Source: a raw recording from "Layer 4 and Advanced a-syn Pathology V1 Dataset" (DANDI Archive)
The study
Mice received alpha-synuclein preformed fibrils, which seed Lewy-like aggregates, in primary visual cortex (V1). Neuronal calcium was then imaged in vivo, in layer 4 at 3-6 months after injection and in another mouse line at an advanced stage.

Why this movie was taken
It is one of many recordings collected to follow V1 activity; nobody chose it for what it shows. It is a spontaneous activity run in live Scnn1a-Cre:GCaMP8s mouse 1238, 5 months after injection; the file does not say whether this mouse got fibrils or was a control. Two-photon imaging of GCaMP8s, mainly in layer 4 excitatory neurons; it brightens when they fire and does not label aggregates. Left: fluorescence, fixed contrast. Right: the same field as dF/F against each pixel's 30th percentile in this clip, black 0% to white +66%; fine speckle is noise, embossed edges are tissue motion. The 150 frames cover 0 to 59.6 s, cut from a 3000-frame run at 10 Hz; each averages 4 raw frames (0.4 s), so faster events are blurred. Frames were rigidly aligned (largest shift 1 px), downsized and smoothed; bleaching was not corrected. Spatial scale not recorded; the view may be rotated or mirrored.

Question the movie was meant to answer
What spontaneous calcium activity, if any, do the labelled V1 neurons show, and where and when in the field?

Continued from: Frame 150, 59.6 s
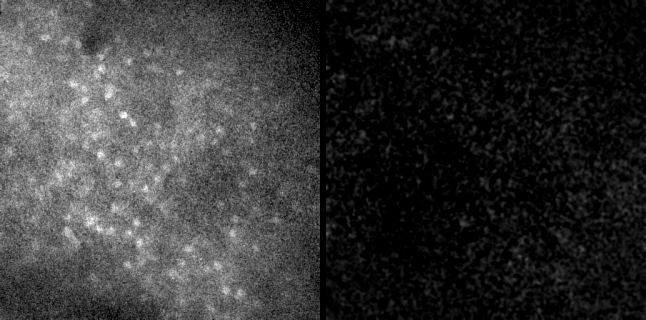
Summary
V1 layer 4 excitatory neurons combine thalamic input with recurrent excitation, and GCaMP8s reports the calcium that enters when they fire. Without a stimulus, the signal here swings between weakly active and quiet phases every one to several seconds, from about 23% above baseline at 16.4 s to 16% below it at 50.8 s, with a slow decline of about 10% over the minute that may be bleaching. It rises mainly in the shared neuropil, and only a few somata stand out each time. The broadest somatic recruitment comes at 3.6–4.4 s and 16.8 s, when seven or more scattered neurons rise together; smaller groups appear at 38.4, 42.8 and 55.2–56.0 s. Some neurons follow their own timing: a marginal neuron is raised from 2.4 s to about 9 s, an outer dense-edge neuron fires through a lull at 30.8–32.0 s, and one beyond the lower cluster stays raised from 43.6 s to about 50 s. Probably shared drive brings the most excitable cells to threshold, and repeated spikes prolong some responses. The deep field-wide falls change somata, neuropil and the vessel gap by similar fractions, so a shared optical component cannot be excluded. They come without large lateral movement or a clear loss of the soma pattern, so movement is not their evident cause, and they do not by themselves show silenced firing.

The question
The movie answers partly. Labelled neurons do show spontaneous activity, sparse and scattered rather than confined to one cluster. The clearest cases are the lone marginal neuron (from 2.4 s), a second marginal neuron at 16.0–18.4 s, the neuron near the paired somata (32.8–33.6 s) and the one beyond the lower cluster (still raised at 46.8 s while almost everything else is dark). Most somata show no distinct burst. Some neuropil rises are stronger on the dense side toward the vessel, as at 38.0 and 42.8 s, while others, as at 12.8 and 16.4 s, are broad. The 0.4 s averaging hides single spikes, and unknown treatment means no effect of alpha-synuclein can be inferred.

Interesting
1. A few neurons fire repeatedly: the lone marginal cell from 2.4 s returns at 38.4 and 42.8 s, the central cell joins it both times, the cell near the paired somata fires at 32.8 and 48.4 s, and the one between the lower cluster and sparse margin at 48.4 and 55.2 s. They may be unusually excitable or share inputs. Cell identity is fairly certain, the cause is not; test recurrence across the full run against time-shuffled traces, after neuropil correction. In other work, fibril seeding raised spontaneous activity in layer 2/3 of somatosensory cortex (PMC8643497), so treated and control mice should be compared.

2. Some neurons hold calcium for several seconds through lulls, notably the cell beyond the lower cluster, which peaks at 44.4, 46.0 and 48.4 s. Repeated firing is likelier than slow clearance alone, because the signal rises again between dips. Moderate confidence; targeted electrical recording with faster imaging would test it.

3. Fast field-wide swings may be real neuropil activity, which is coherent over at least 200 µm in layer 2/3 (PMC5519560), or an optical change. Blood-volume effects on the population average were near 1% in V1 layer 2/3 at locomotion onset (PMC12119086), much smaller than these swings, and another run of this mouse swings about half as much. Low confidence in the cause; record running, pupil and a calcium-independent reference fluorophore, with laser power and volumetric imaging to track focus.

